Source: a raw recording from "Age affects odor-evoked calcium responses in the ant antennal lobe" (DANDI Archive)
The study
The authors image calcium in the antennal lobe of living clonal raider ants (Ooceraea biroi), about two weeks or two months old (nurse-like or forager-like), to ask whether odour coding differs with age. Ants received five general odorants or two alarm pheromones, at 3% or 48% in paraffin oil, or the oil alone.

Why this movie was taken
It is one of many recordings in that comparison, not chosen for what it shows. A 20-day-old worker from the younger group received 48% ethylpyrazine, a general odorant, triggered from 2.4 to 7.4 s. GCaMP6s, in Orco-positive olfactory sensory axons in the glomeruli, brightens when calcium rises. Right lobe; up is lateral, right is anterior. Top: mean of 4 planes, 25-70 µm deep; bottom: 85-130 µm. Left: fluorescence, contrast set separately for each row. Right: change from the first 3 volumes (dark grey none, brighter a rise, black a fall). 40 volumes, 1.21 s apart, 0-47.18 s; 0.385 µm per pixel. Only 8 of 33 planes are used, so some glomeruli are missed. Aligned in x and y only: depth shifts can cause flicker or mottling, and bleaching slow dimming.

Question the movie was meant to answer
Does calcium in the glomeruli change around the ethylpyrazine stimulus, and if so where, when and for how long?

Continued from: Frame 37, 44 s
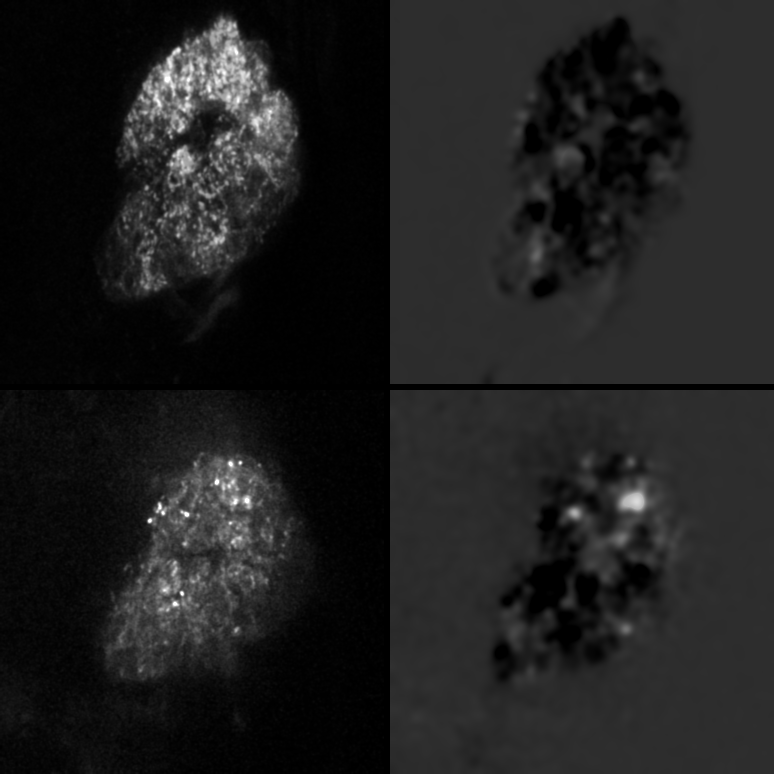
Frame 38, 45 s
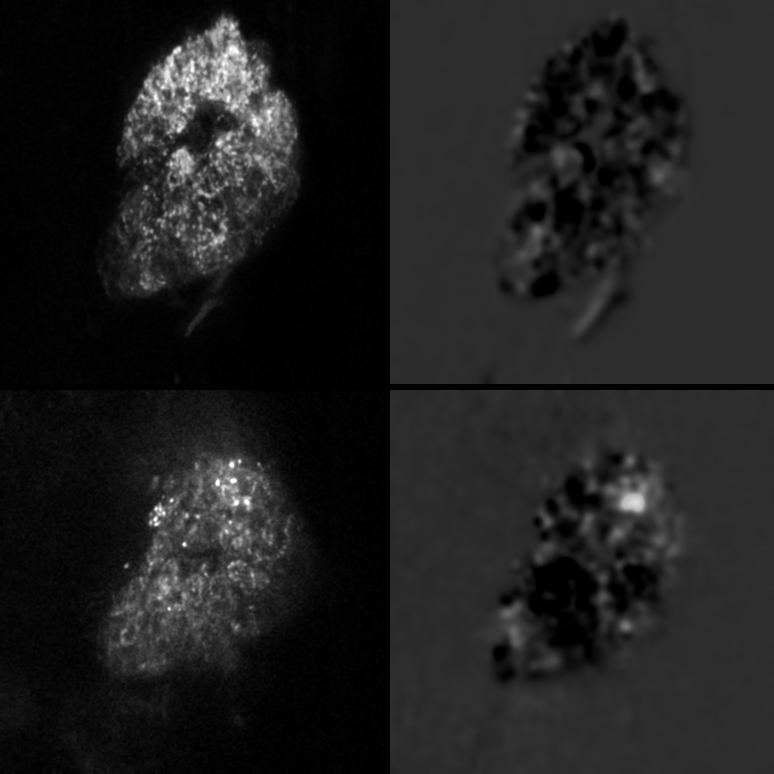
The sensory axons of the anterior-lateral glomerulus hold high calcium more than 37 s after the valve closed, and their plateau survives another abrupt tissue shift. The site broadens from a wedge to a block without losing brightness, so the narrowing at 44 s was not clearance.

The posterior spot that had strengthened until 44 s disappears within one volume, along with its bright punctum. GCaMP6s normally takes longer to decay from a calcium rise, so terminals leaving the sampled planes is now much the likelier explanation, and spontaneous firing the weaker one. The medial process sharpens again in the same step, and small ring-like glomerular outlines become clearer in the deep lobe.

The deep centre darkens sharply while posterior-medial patches brighten, an opposed change that fits displacement better than bleaching or lobe-wide inhibition. The faint brightening around the main site is patchy and arrives with this shift, so it is not evidence that the odour response is spreading.

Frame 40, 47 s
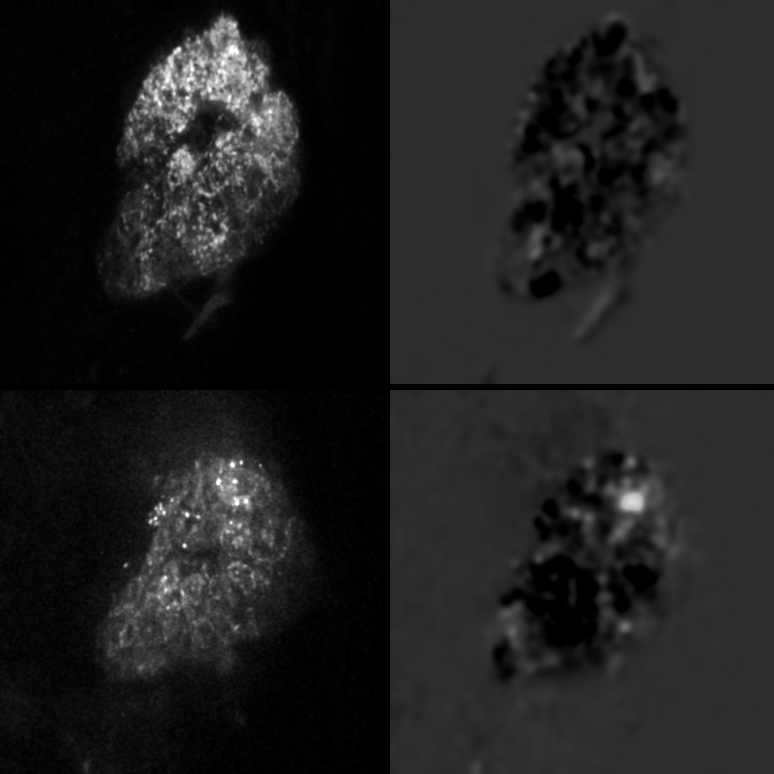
The sensory axons of the anterior-lateral glomerulus still hold high calcium as the recording ends, almost 40 s after the valve closed. Fluorescence there is still about 2.5 times rest, against about 2.8 over the early plateau, so calcium has sagged only partly and its return to rest lies beyond this movie. A rise over a few seconds followed by such a long plateau fits drive that outlasts the pulse, probably lingering ethylpyrazine, slow receptor shut-off or both; slow calcium clearance may contribute.

A weak patch medial to the site lengthens into a streak, but patches there have come and gone with tissue shifts, so it is not convincing recruitment. The posterior spot lost at 45 s partly returns, as a punctum drifting through the planes would. The lateral-tip pair is at rest; the spot still visible there is the later one anterior to it. The deep centre stays dark, without separating movement and bleaching from inhibition.

In these planes, ethylpyrazine's strong, lasting input is therefore confined to one glomerulus, or part of one. The lateral-tip pair and the shallow anterior glomerulus probably received weaker input that has faded; unsampled depths could hold others.

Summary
Olfactory sensory axons carry odour input from the antenna into the antennal lobe, where axons thought to share a receptor converge on one glomerulus. Receptor-Orco channels depolarise the neuron, spikes open calcium channels in its terminals, and GCaMP6s reports that presynaptic calcium rise.

Before the odour (0-2 s) the terminals show only movement-like mottling. The valve opens at 2.4 s, and one compact site in the deep anterior-lateral lobe emerges at 5-6 s, is clear by 7 s and climbs to about 2.8 times its resting fluorescence by 11-12 s. Calcium there stays high to the last volume at 47 s, almost 40 s after the valve closed, sagging only partly, to about 2.5 times rest, mostly after 27 s. Two weaker inputs probably accompany it. A pair of spots at the deep lateral tip rises from 8-10 s, peaks 50-70% above rest at 12 s and returns to rest by about 34 s. A shallow anterior glomerulus stands 20-40% above rest at about 12-28 s, then fades. Most other flickering patches, and glomeruli that alternate between rings and filled discs, reflect tissue moving through the sampled depths.

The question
Calcium rises around the stimulus, strongly in one deep anterior-lateral glomerulus, or part of one. That site is absent at 0 s, evident at 7 s, and strong at 22, 39 and 47 s, so its duration of about 40 s is only a minimum. The lateral-tip and shallow anterior responses are smaller and briefer. Depth flicker makes them less certain here, but the same places also brighten in another ethylpyrazine recording from this ant, and a patch at a similar shallow anterior place does so in two other ants given ethylpyrazine. None of the three places brightens when this ant receives 4-methyl-3-heptanol, so they are not a general effect of opening the valve.

In that other ethylpyrazine trial these places led, but most of the deep lobe then brightened and largely recovered by 47 s, so the sparseness here is not fixed. No oil control was available, depth drift could affect the plateau's size, and unsampled planes could hide other responses. The movie says nothing about age.

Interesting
1. The main response far outlasts the pulse, while the lateral-tip pair recovers within about 25 s. Odour may linger and drop below the weaker axons' threshold first, or the main receptors may shut off slowly. In fly larvae a 0.5 s pulse of certain odorants can keep a receptor firing for minutes, a property of the odorant-receptor pairing (PMC4735300). I am confident of the persistence but not of its cause. Photoionisation measurements of odour at the ant, longer recordings, lower doses and antennal electrophysiology would separate these.

2. Several shallow glomeruli appear as rings with dim centres (22 s). Sensory endings may concentrate in an outer shell, as in honeybees (PMC5660842), leaving the core to other neurites. I am moderately sure. High-resolution stacks with synaptic and projection-neuron labels would test it.

3. The deep central lobe darkens after odour while one glomerulus stays bright (39 and 47 s). Presynaptic inhibition could sharpen the odour code this way, but my confidence is low. Abrupt reversals favour movement with bleaching added, and a similar dimming follows 4-methyl-3-heptanol in this ant. Imaging with a calcium-insensitive reference fluorophore, oil-only trials and GABA receptor blockers would test it.

